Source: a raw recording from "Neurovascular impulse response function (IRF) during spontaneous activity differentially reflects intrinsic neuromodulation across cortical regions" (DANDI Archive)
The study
The authors use widefield imaging of dorsal cortex in awake, head-fixed mice to ask whether the coupling between spontaneous neuronal activity and haemodynamics depends on neuromodulation. Pupil, whisking and body movement track arousal.

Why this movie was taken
It is one of many resting-state recordings, not chosen for its content; no stimulus is given. Female Thy1-jRGECO1a mouse Thy1_306, with an implanted cannula; window over one hemisphere, anterior up (the picture may be rotated or mirrored). Three panels show the same field: left, neuronal calcium (jRGECO1a); middle, norepinephrine (GRAB-NE sensor); right, total haemoglobin (blood volume, from reflectance). Brighter is more and darker less, relative to each pixel's clip median, so constant differences are removed. Ranges, black to white: calcium -4.8 to +8.3% dF/F, GRAB -4.3 to +4.7% dF/F, haemoglobin -2.8 to +4.1 uM. 181 frames cover 54 s, about 0.3 s apart; in the middle and right panels every second frame is interpolated. Single cells are not resolved. Fluorescence was corrected for haemoglobin absorption, but vessel artefacts can remain; motion and bleaching were not corrected for this clip. Pupil (recording median 50% of eye diameter) was smallest at about 10-14 s (47-48%) and largest at 32-38 s (63%); movement was highest at 6-8 and 38-40 s. No scale bar.

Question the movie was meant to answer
How do calcium, norepinephrine and blood volume vary over space and time during spontaneous activity, and how are they related to each other and to arousal?

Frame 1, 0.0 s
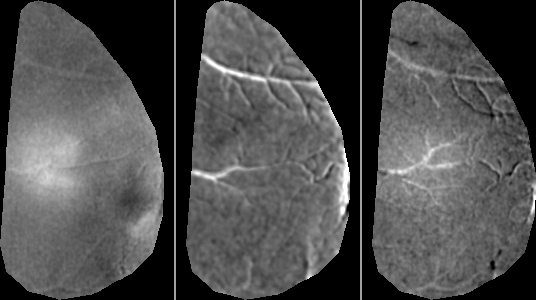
Excitatory neurons of the mouse's dorsal cortex, mostly pyramidal cells, carry jRGECO1a, so the calcium signal reports their pooled spiking and synaptic activity, including signal from dendrites and axons. Noradrenergic axons from the locus coeruleus branch widely through this sheet and release norepinephrine with arousal, which GRAB-NE detects. Pial arteries feed the tissue. In other work, local activity dilates arterioles and raises blood volume about a second or so later, whereas norepinephrine can constrict vessels and also alter neuronal firing. With no stimulus, the recording asks how these three signals move together as arousal drifts.

At the start, activity is patchy: a medial population, probably in sensorimotor cortex beside the midline (the straight edge), is well above its median calcium level, while a small lateral area is suppressed next to a more active patch. Over that medial population, a branching vessel tree and faintly the tissue around it hold extra blood, which fits local neurovascular coupling, although one frame cannot show which came first. Norepinephrine in the tissue between vessels is slightly below its median (about 0.9% dF/F) and has no matching hotspot. The bright vessels in that panel probably reflect residual haemoglobin or motion artefact, not transmitter release.

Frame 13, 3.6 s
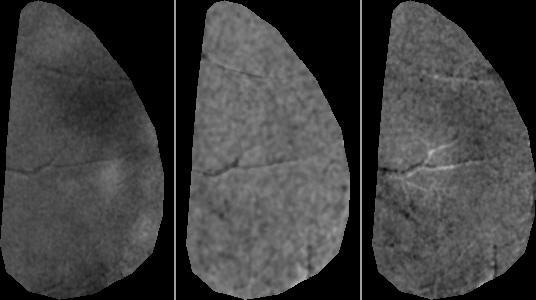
The medial population's burst ends within about 0.6 s, while the extra blood over it lasts longer. Haemoglobin stays raised as a diffuse halo at 0.6 s, when calcium there is already near its median. Blood across the hemisphere then dips by about 1 uM at 1.2 s and recovers by 1.8 s, but the medial territory stays fuller than its surroundings until about 2 s. This favours activity first and blood second, as expected if arterioles relax more slowly than neurons fall silent.

Activity then appears as brief, separate bursts in lateral cortex, probably somatosensory, each changing within about 0.6 s. The strongest, at 3.0 s, is nearly gone now, and an anterolateral region has dropped below its median. Recurrent excitation cut short by inhibition or adaptation could explain this. No matching local blood rise is visible yet.

Norepinephrine rises evenly between vessels to a short peak of about 0.8% at 2.4 s and is back below its median by 3.6 s. A brief diffuse release would look like this, but a sensor that cannot bind norepinephrine shows swings of similar size in another mouse, so release is not secure. The paired bright and dark vessel edges point to brain motion rather than vascular change.

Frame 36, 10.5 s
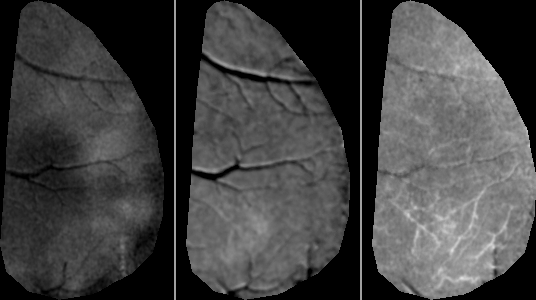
Excitatory activity rises across nearly the whole hemisphere near the end of the movement bout and lingers in posterior cortex, probably including visual areas, whose arteries then fill. Calcium climbs at 7.5 s and peaks almost everywhere at 7.8 s, most strongly posteriorly at nearly 5%. A posterior focus persists at about 2-2.6% until 9.3 s while other cortex falls below its median, and it has ended by 9.6 s. Posterior blood begins to exceed its surroundings at about 9.6 s, and by 10.5 s a branching arterial tree and the tissue over the same territory hold extra blood. The match in place suits delayed neurovascular coupling. However, the hemisphere-wide burst itself was followed by no blood rise for about two seconds, and by 10.5 s filling also reaches cortex that has fallen quiet, so local firing is not the only drive.

Before this, lateral populations keep bursting briefly. One active at 6.0 s is below its median by 7.2 s, and at 9.3 s a posterolateral patch is deeply suppressed beside the posterior focus, which suggests local inhibition or adaptation.

Norepinephrine in the tissue is about 1% below its median by 10.5 s, as the pupil nears its minimum, which suits low arousal and possibly weaker vasoconstriction. Its faint posterior patch overlaps the blood rise, and a patch there follows blood in another recording of this mouse, so imperfect haemoglobin correction is the likely cause.

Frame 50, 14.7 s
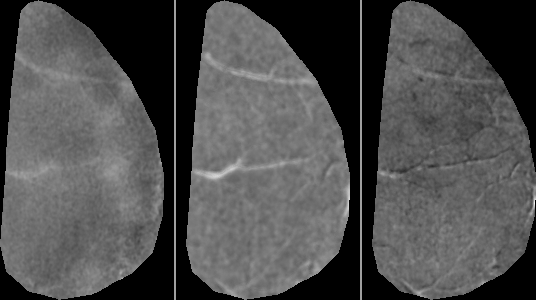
The cortex passes through a low-arousal trough and then recovers. Excitatory activity stays about 1-2% below its median across most of the hemisphere at 11.1-12.6 s, near the pupil minimum, perhaps as populations enter a synchronised quiet state. A small lateral population still bursts at 12.0 s, and a posterolateral one at 13.2-14.1 s beside suppressed tissue. By 14.7 s, calcium has risen broadly.

Norepinephrine is deepest at 10.8 s (about -1.9%), rebounds briefly at 11.4 and 13.2 s, is low again at 12.0-12.6 and 13.8 s, and nears its median by 14.7 s. The overall dip suits reduced locus coeruleus output, since noradrenergic axons follow the pupil in other mice (PMC5105162), but swings this fast probably include motion or blood artefact. The extra anteromedial dip is a ring-shaped patch that darkens with rising local blood in another recording of this mouse, so it need not mark lower release.

Posterior arteries and tissue are fullest at 10.8-11.1 s and then partly empty. Blood volume is diffusely high again at 13.2 s despite the preceding calcium trough, so a one-second lag behind local activity is not the whole story. It falls by 14.7 s, most clearly in anterior and medial cortex. A delayed response to the trough, constriction by norepinephrine, or both could explain this. Sharp vessel edges still indicate motion.

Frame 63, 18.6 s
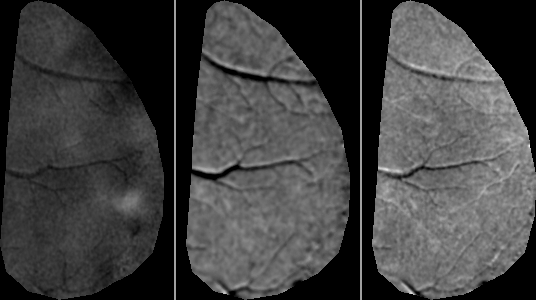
Lateral and posterolateral populations, probably in sensory cortex, take brief turns firing while the rest of the hemisphere fluctuates. Posterolateral calcium is suppressed at 15.3-15.6 s, active at 15.9 s, strong in a slightly more medial focus at 16.2 s (nearly 5%), suppressed again at 16.8 s and active at 17.1 s. The lateral margin then fires hardest, at 17.7 s (almost 6%), as central cortex drops to about 3% below its median. A small posterolateral focus at 18.0 s is gone by 18.3 s and barely returns at 18.6 s. Local recurrent excitation, ended by inhibition or adaptation, could produce such switching. An anterolateral population, active at 16.8-17.4 s, is silent by 17.7 s, so the regions are not locked together. Calcium elsewhere is low by 18.3-18.6 s.

Blood volume stays low until 18.0 s, then rises across nearly the whole hemisphere by 18.6 s, including arterial branches near the posterolateral focus. This breadth argues against any one burst as the sole cause; shared arterial dilation is possible.

Norepinephrine is diffusely higher at 18.0 s and lower at 18.6 s. This opposes blood volume, but so rapid a reversal could include motion or residual haemoglobin absorption, so vasoconstriction followed by release from it remains unproven.

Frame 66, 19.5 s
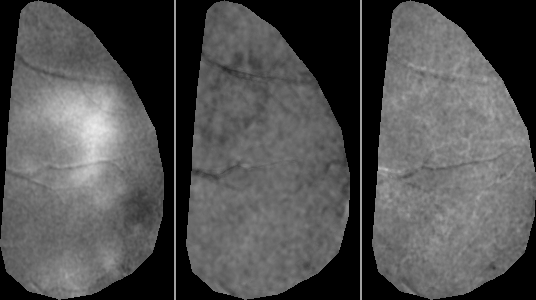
A large central population, probably sensorimotor cortex, is recruited into a strong shared burst while its lateral neighbours fall silent. The posterolateral burst has ended by 18.9 s, when the lateral margin drops below its median. Calcium then builds across central cortex at 18.9-19.2 s and is strongest at 19.5 s, when weaker posterior patches are also active. It grows largely in place over about 0.6 s, which suits recurrent excitation or common thalamic input better than a wave spreading from the earlier burst. Inhibition or adaptation could keep the lateral tissue quiet.

Norepinephrine falls by about 0.4% between 18.6 and 19.2 s, so no visible rise in release precedes this burst.

Blood volume holds the hemisphere-wide gain it made at 18.6 s, staying about 0.4 uM above its median at 19.2 s even as vessel edges weaken, so that gain was not motion alone and shared arterial dilation remains possible. It edges upward by 19.5 s without a clear local gain over the active territory; any neurovascular response to this burst is still pending.

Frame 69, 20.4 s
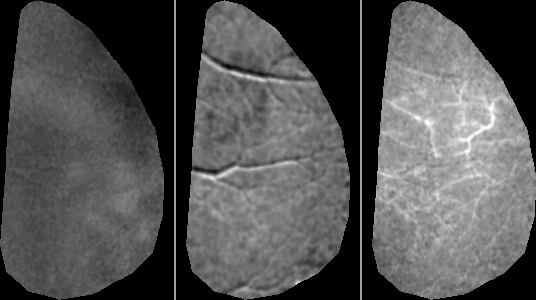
The central population stops firing and the arteries over it fill, the cleanest activity-then-blood sequence since the posterior burst. Its calcium drops from about 4% at 19.5 s to about 2% at 19.8-20.1 s and reaches or falls slightly below its median across the territory at 20.4 s, probably through inhibition or adaptation. Anterolateral cortex sinks a little, while the posterolateral population recovers weakly.

Blood over the burst already exceeds its surroundings at 19.8 s, about 0.3 s after the calcium maximum. Arterial branches over and lateral to the burst are full by 20.4 s, with about 2 uM extra in the tissue between them, just under a second after that maximum. They brighten along their whole width, without the paired edges of the larger vessels, so dilation is more likely than motion. This supplies the response still pending at 19.5 s. Finer branches and tissue fill well beyond the burst, posteriorly too, suggesting dilation conducted along vessels or shared input.

Norepinephrine in tissue recovers by about 1% between 19.2 and 19.8 s, to just below its median, and holds there at 20.4 s. This comes after the burst began. Strong paired vessel edges indicate brain motion, and the lower anteromedial patches overlap rising blood, so no release event can be claimed.

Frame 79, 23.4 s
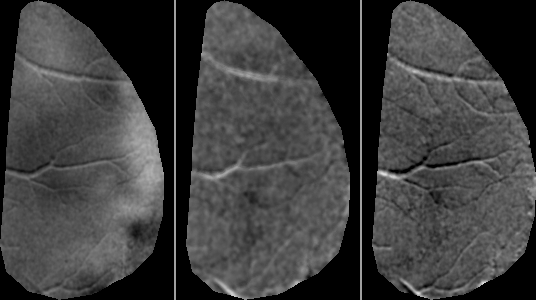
Activity moves among lateral populations and then recruits much of the lateral margin, probably somatosensory cortex. The posterolateral population fires at 21.0-21.3 s, joined by a posterior patch, and both are below their median by 21.9 s. Lateral calcium builds from 22.5 s and extends along the margin by 23.4 s, while a posterolateral pocket stays suppressed from 22.8 s. Recurrent excitation bounded by inhibition could explain this; a frontal patch rising at 22.8 s hints at long-range coupling.

The lateral artery that filled after the central burst empties slowly, still faintly visible at 22.5 s, which supports real dilation. The wider tissue filling is largely gone by 21.0 s as vessel edges sharpen, so my case for conducted dilation is weaker.

Norepinephrine is diffusely higher at 21.9 s and lower by 22.8 s, when blood volume is high, but both are low at 23.4 s. Their opposition is therefore inconsistent, with motion again strong. No blood rise follows the lateral burst yet.

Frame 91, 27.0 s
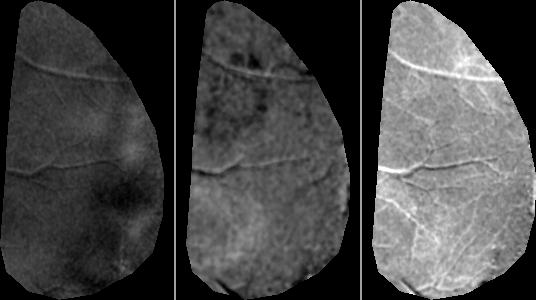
Two successive calcium bursts are each followed by filling of vessels over the same territory, strengthening the case for local neurovascular coupling. The lateral burst collapses into suppression by 24.0 s as posterior cortex, probably visual, fires. Posterior vessels and tissue then hold extra blood at 25.2 s. An anterolateral population becomes active at 24.6 s and peaks at 25.5 s, and blood pools over it at 26.4 s, about 1.4 uM above its surroundings.

Elsewhere calcium has been low since 24.9 s, deepest at 26.1 s (almost 3% below its median), yet by 27.0 s blood volume is high across the hemisphere (about 1.4 uM). Delayed summation of the two responses, shared arterial dilation or loss of tone in low arousal could explain this. The lateral burst still has no clear local blood rise. The central vessel tree and the tissue around it stay depleted from 24.0 to 26.4 s, over cortex whose calcium is low, and partly without paired edges, so some real loss of blood after local silence is likely alongside motion.

Norepinephrine rises diffusely at 24.0 s, but motion follows, and at 27.0 s it is about 1.4% below its median. The lower anteromedial ring and higher posteromedial patch then both overlie blood-filled tissue. A ring that follows blood also appears with a sensor that cannot bind norepinephrine, so residual haemoglobin error explains them better than uneven release.

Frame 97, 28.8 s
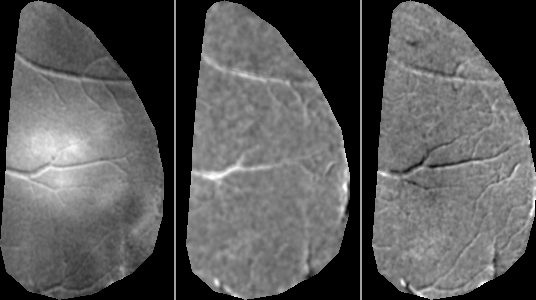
The cortex leaves a roughly two-second quiet spell when a large central population, probably sensorimotor cortex reaching to the midline, fires together. Its calcium is low at 28.5 s and strongly raised by 28.8 s. Beforehand only weak, brief activity appears: a central band at 27.3 s, then lateral patches from 27.6 to 28.2 s. The burst begins centrally rather than growing out of the last lateral patch, so recurrent excitation or common thalamic input is likelier than local spread.

Blood volume falls across the hemisphere to near its median by 28.2 s, probably a delayed response to the calcium trough or a return of arterial tone. It then rises evenly by about 0.5 uM by 28.8 s, reaching lateral and posterior cortex too, which is too broad to be a response to a central burst that has only just appeared. Any local filling from that burst is still pending. Central vessels look depleted, but motion may contribute.

Norepinephrine is still low at 28.2 s, then rises evenly to its median by 28.8 s. Because blood fell first, this rise did not cause the fall, and it now coincides with a small gain of blood rather than constriction. It may accompany rising arousal and help excite the cortex, although residual absorption or motion could contribute.

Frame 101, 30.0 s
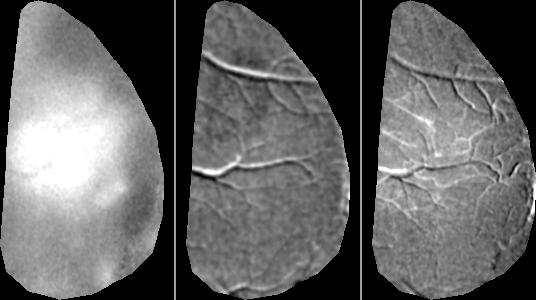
The central population's burst grows into the strongest so far, and the arteries over it fill while its neurons are still firing. Calcium intensifies largely in place and exceeds the display range at its core from 29.4 s and over a wider area from 29.7 s. A second focus on its posterolateral flank appears at 29.1 s, and posterior cortex rises to about 3% by 29.7 s. This suits recurrent excitation recruiting connected areas, while the posterolateral margin stays near its median, which suggests inhibition limits the burst's extent.

Blood first rises across the hemisphere, by about 1 uM at 29.4 s and only slightly more over the burst. By 30.0 s it is concentrated on the active territory (about 1.5 uM) while lateral and posterior cortex lose their gain, which favours local coupling. Fine arterial branches brighten along their width from about 29.4 s and are clearly full at 30.0 s, so dilation is likely, starting roughly 0.6 s after the burst appeared and becoming clear by 1.2 s. Paired edges on larger vessels still indicate motion.

Norepinephrine slips to about 0.5% below its median by 30.0 s, so the even rise at 28.8 s was not sustained and probably does not explain this burst. The deeper anteromedial dip partly overlaps the filling territory and lies in a patch that darkens with local blood in another recording of this mouse, so residual haemoglobin absorption is its likelier cause.

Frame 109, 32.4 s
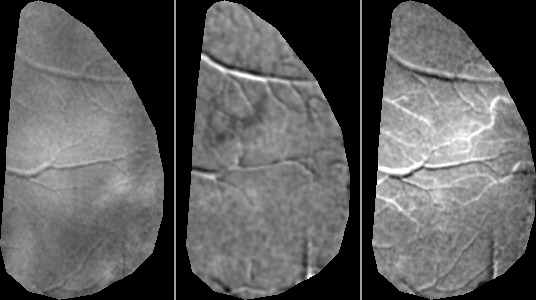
The central population keeps firing with strong fluctuations, and the arteries over it keep filling. Its calcium extends anterolaterally at 30.3-30.6 s, drops to about 5% around two foci at 30.9 s, returns to 7-8% at 31.5 s over much the same territory, and is still about 3% above its median at 32.1-32.4 s. Recurrent excitation repeatedly cut back by inhibition or adaptation could explain this. Posterior calcium, raised at 31.5-31.8 s, has nearly returned to its median by 32.4 s, when a weak lateral patch is active.

Blood builds in central branches and tissue to about 2.5 uM at 31.8 s, roughly two seconds after calcium first reached its plateau, and the winding anterolateral artery fills by 30.6 s and stays full at 32.4 s. This long build-up suggests that successive vascular responses sum while firing continues. Anterior cortex loses a little blood at 30.6-31.2 s, then recovers; diversion or constriction is possible, but motion is strong.

Norepinephrine stays about 0.5% below its median to 31.2 s and is back at it by 32.4 s as the pupil widens. A deeper anteromedial ring persists over blood-filled cortex; because it darkens with local blood in another recording of this mouse, residual absorption is a likely cause, and the even recovery elsewhere is the better guide to release.

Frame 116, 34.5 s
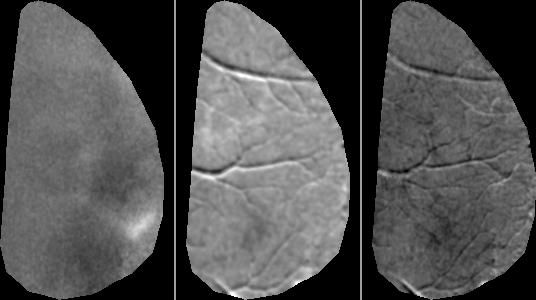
Norepinephrine rises across the hemisphere as blood drains from it, the clearest opposition so far. Tissue GRAB-NE is slightly higher by 33.0 s, clearly raised by 33.6 s and still high at 34.5 s, including the former anteromedial deficit. With the pupil near its widest, this suits broad locus coeruleus release.

Blood volume starts easing by 32.7-33.0 s, is near its median by 33.6-33.9 s and falls below it almost everywhere by 34.5 s. The central burst's end could explain the initial emptying, but the depletion of cortex that had filled little suggests added constriction, probably by norepinephrine. Undercorrected absorption could exaggerate the opposition, although a posterior patch is relatively low in both signals by 34.5 s.

A posterolateral population fires from 33.0 s through 34.5 s between suppressed neighbours, consistent with recurrent excitation bounded by inhibition; anterior cortex bursts only briefly at 33.9 s. Neither gains blood clearly, so local coupling may be weakened or masked. Higher norepinephrine therefore does not accompany uniformly higher calcium.

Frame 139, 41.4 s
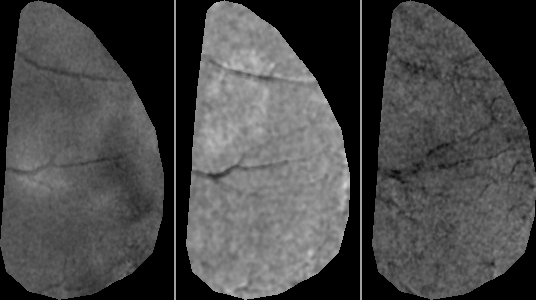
The cortex stays in a high-norepinephrine state for about seven seconds, while excitatory populations keep bursting and the stronger bursts still draw blood. GRAB-NE remains above its median across tissue, highest at 36.0 s (1.8%) and 39.0-39.6 s, fitting sustained locus coeruleus release during wide pupil and the 38-40 s movement. The anteromedial excess at 35.4 and 40.8-41.4 s coincides with low blood, so residual absorption probably adds to it.

Blood volume is low on average but not continuously. It is about 1 uM below its median at 35.4 s, back near it at 36.0-36.6 and 39.6 s, and lowest at 40.8 s (about 1.5 uM below). The winding anterolateral artery is depleted at 35.4 s and central branches are dark along their width at 40.8 s, which favours real constriction over motion alone. Norepinephrine could cause it, yet its peak at 36.0 s meets recovering blood and its weakest value of the period meets the lowest blood, so the two do not oppose each other moment by moment.

Calcium rises broadly at 35.4-35.7 s and concentrates in anterolateral bursts at 36.0, 36.9 and 38.1 s. Blood there stands about 1 uM above its surroundings at 36.6 s and 0.8 uM at 39.0-39.6 s, so local dilation persists on a lower background. After a posterolateral burst at 40.2 s, that territory only loses less blood than the rest. Calcium is near or slightly below its median by 41.4 s.

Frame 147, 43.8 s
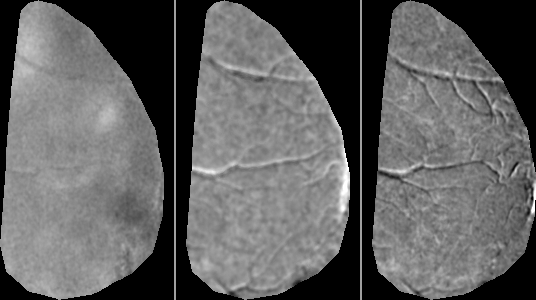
The cortex emerges from a brief lull as excitatory populations fire at scattered sites and activity rises across the hemisphere, culminating in a strong posterior burst. Lateral-margin cells burst at 41.7 s while central calcium is still about 1.5% below its median. Separate anterolateral and posterior foci follow from 42.3 to 42.9 s, and by 42.6 s calcium is above its median almost everywhere. At 43.2 s posterior cortex, probably visual, reaches about 5%, while a posterolateral pocket stays suppressed. Most foci last about 0.3-0.6 s, which suits recurrent excitation curtailed by inhibition. A frontal population beside the midline stays active through 43.2-43.8 s, outlasting them. Shared thalamic or neuromodulatory drive could lift the whole sheet.

Norepinephrine remains above 1% until 43.2 s, then eases to about 0.6% at 43.8 s, perhaps as locus coeruleus release wanes. Blood volume has nevertheless recovered from its deep low: it is about 0.5 uM above its median at 42.0 s, at its median from 42.6 to 43.2 s, and 0.5 uM above again at 43.8 s. Recovery while norepinephrine is still high weakens a simple constriction account. Posterior tissue is only slightly fuller than the rest at 43.8 s, so a response to the posterior burst is at most beginning, and strong paired vessel edges indicate motion.

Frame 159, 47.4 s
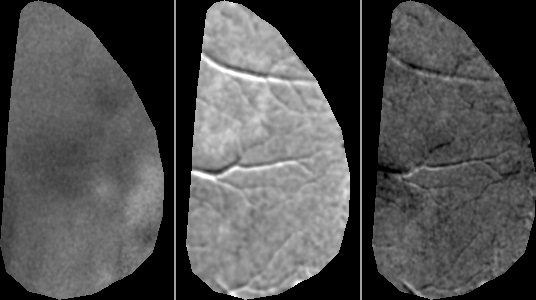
The cortex loses blood again while its excitatory neurons are broadly active, and this time blood drains before the clearest norepinephrine rise. Posterior tissue first holds extra blood at 44.4 s, about 0.7 uM above its surroundings and 1.2 s after the posterior burst, which fits local coupling even with arousal high. Haemoglobin then falls across the hemisphere from 45.0 s, is lowest around 45.6 s and stays low through 47.4 s. Tissue GRAB-NE is at its median at 44.4 s, about 0.4-0.6% above it at 45.0-45.6 s and clearly high only at 46.8-47.4 s. Norepinephrine may sustain constriction, but its visible rise does not readily explain the onset; lingering effects of earlier release could contribute. The easing at 43.8 s was therefore only a brief lull.

Calcium is raised across the whole sheet from 44.1 s, by about 3.6% at first and about 2% until 46.8 s, fitting the wide pupil. A centromedial burst at 44.4 s weakens by 45.0 s, and lateral and posterior populations then take turns around less active pockets, consistent with recurrent excitation limited by inhibition. The centromedial territory loses blood with the rest about a second after its burst, so any local dilation there is overridden. By 47.4 s calcium has returned to about its median, with the lateral margin still active, even as norepinephrine rises.

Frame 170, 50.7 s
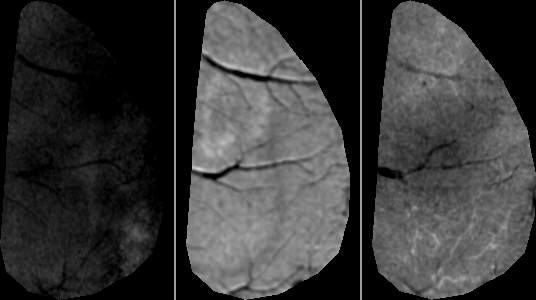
Excitatory firing collapses across the hemisphere, blood drains further from the silenced centre, and only then do posterior arteries begin to refill. Lateral populations fire briefly from 48.0 s and culminate in a strong lateral-margin burst at 49.2 s. By 49.5 s the burst is gone and central cortex is suppressed. By 50.7 s calcium is about 3.6% below its median nearly everywhere except a posterolateral patch, perhaps because recurrent networks have entered a shared silent state. The mouse is unusually still at 48-50 s, which suits a lapse in arousal. GRAB-NE shows no comparable drop, which argues against a purely shared optical cause.

Tissue norepinephrine falls from about 1.6% at 48.0 s to its median at 49.2 s, then recovers partly by 50.4 s. The anteromedial ring that brightens then overlies blood-poor cortex, so residual absorption probably contributes.

Blood volume sinks to about 1 uM below its median at 50.4 s, and 2 uM below over central and medial cortex, 0.6-0.9 s after neurons there fell silent. The match in place suits local coupling working downward. At 50.7 s, in a frame blended from its neighbours, fine posterior arteries appear filled along their width, so dilation is starting. No strong posterior burst preceded it, so waning constriction is a better guess than local activity.

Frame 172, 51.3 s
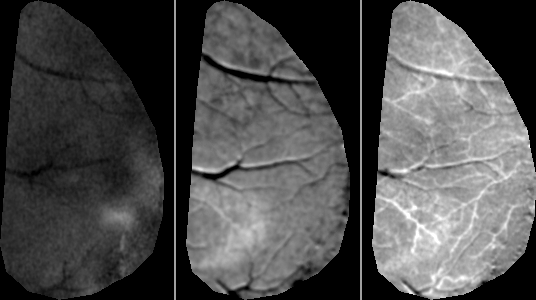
Arteries fill across the whole hemisphere while most excitatory neurons stay quiet, so current local firing does not explain the filling. Blood volume swings from about 1 uM below its median at 50.4 s to 0.6 uM above it at 51.0 s and higher still by 51.3 s. Posterior branches lead, their trunks toward the midline and lateral margin follow, and by 51.3 s central and anterior branches and tissue fill too, although the centre started from a deeper low. They brighten along their width, so dilation is likely, perhaps conducted upstream from fine branches, although paired edges on the largest vessels indicate motion. In other head-fixed mice, falling asleep brings large arteriole dilations (PMC7758068), so a lapse in arousal is possible, though no EEG tests it here.

Norepinephrine falls by about 1% between 50.4 and 51.0 s, together with the blood rise. Waning constriction as locus coeruleus release subsides is therefore a good candidate, though which came first is not resolved. The lost anteromedial excess and the new posteromedial patch both track blood beneath them. Rings that follow blood also appear with a sensor that cannot bind norepinephrine, so neither is good evidence of local release.

Calcium remains suppressed at 51.0 s and recovers partly by 51.3 s, when a small posterolateral population fires, too late to have started the dilation. Central cortex refills despite persistent silence, so local downward coupling cannot be what controls it now.

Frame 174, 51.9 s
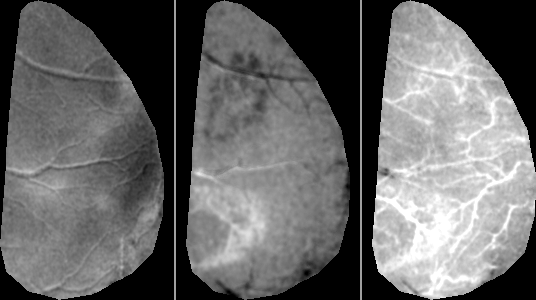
The arteries are at the height of their filling as excitatory neurons emerge from shared silence. Blood volume is greatest at 51.6 s, about 2.7 uM above its median in tissue, and holds at 51.9 s. Dilation had started during the silence, so this firing did not trigger it. The winding anterolateral artery, depleted in the high-norepinephrine state, is filled along its width, and posteromedial tissue exceeds the display range. Filling this strong and diffuse, in tissue as well as vessels, makes dilation likelier than motion.

Calcium returns to about its median across most tissue by 51.6 s and is slightly above it by 51.9 s, with anterolateral, central and posterior cortex recovering together. The lateral margin remains suppressed, perhaps through inhibition, while a posterolateral strip is active. Shared thalamic drive could explain the broad recovery.

Norepinephrine outside the patchy areas is near its median, so it does not fall further as blood peaks. Anteromedial patches darken, and the posteromedial patch sharpens into a ring matching the blood-filled tissue and sparing the same less-filled centre. Both patches track blood in another recording of this mouse, so haemoglobin error is likely. It has opposite signs in the two places, perhaps from uneven sensor depth or expression, so one uniform correction fault cannot explain both.

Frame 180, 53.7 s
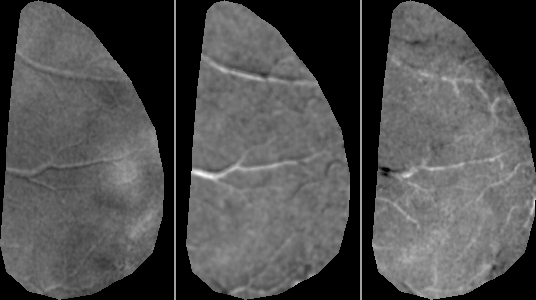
The arteries empty rapidly as excitatory cortex becomes active again, ending the large dilation. Filling holds at about 2.4 uM through 52.2 s, falls to 1.3 uM by 52.8 s and is near its median by 53.7 s, lowest anteriorly, with only larger branches and posterior tissue modestly raised. A delayed response to the shared silence around 50.7-51.0 s could contribute, as could arteries regaining tone after overshooting.

Tissue norepinephrine does not rise as blood leaves. It slips from about 0.3% above its median at 52.2 s to 0.5% below it at 53.4 s and only begins to recover by 53.7 s, so returning release does not readily explain the emptying. The anteromedial deficit and the posteromedial GRAB-NE ring fade with the blood beneath them, strengthening the contamination reading.

Central and anterolateral populations peak at 52.5 s, posterior cortex at 52.8 s, and calcium then sinks to about its median by 53.4 s. The rise gains no clear filling within a second. Posterolateral cells keep firing, and laterally the formerly suppressed tissue becomes active by 53.7 s, consistent with release from inhibition or recovery from adaptation.

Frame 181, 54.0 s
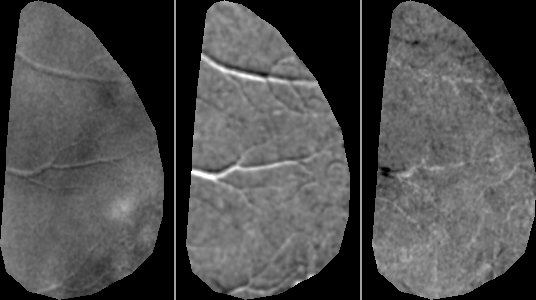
Posterolateral excitatory neurons pass activity to adjacent tissue while the arteries finish emptying. At 53.7 s the calcium focus lies just anterior to a suppressed pocket. By 54.0 s that focus has faded and a compact burst occupies the pocket's edge and tissue just posterior to it, while the more posterior active strip weakens. Recovery from inhibition or adaptation, with excitation from the neighbours, could produce this handover, but separate populations firing in turn would look the same. An anterolateral pocket stays suppressed and a posterior one deepens, so activity remains local.

Arterial branches lose most of their remaining extra blood and tissue settles near its median, with no filling yet over either focus; any response to the new burst would fall after the recording ends.

Tissue norepinephrine stays near its median, without the earlier anteromedial deficit. Sharper paired vessel edges indicate renewed brain motion, so no release can be claimed. The clip ends with arterial tone apparently restored, but norepinephrine's part in restoring it remains unproven.

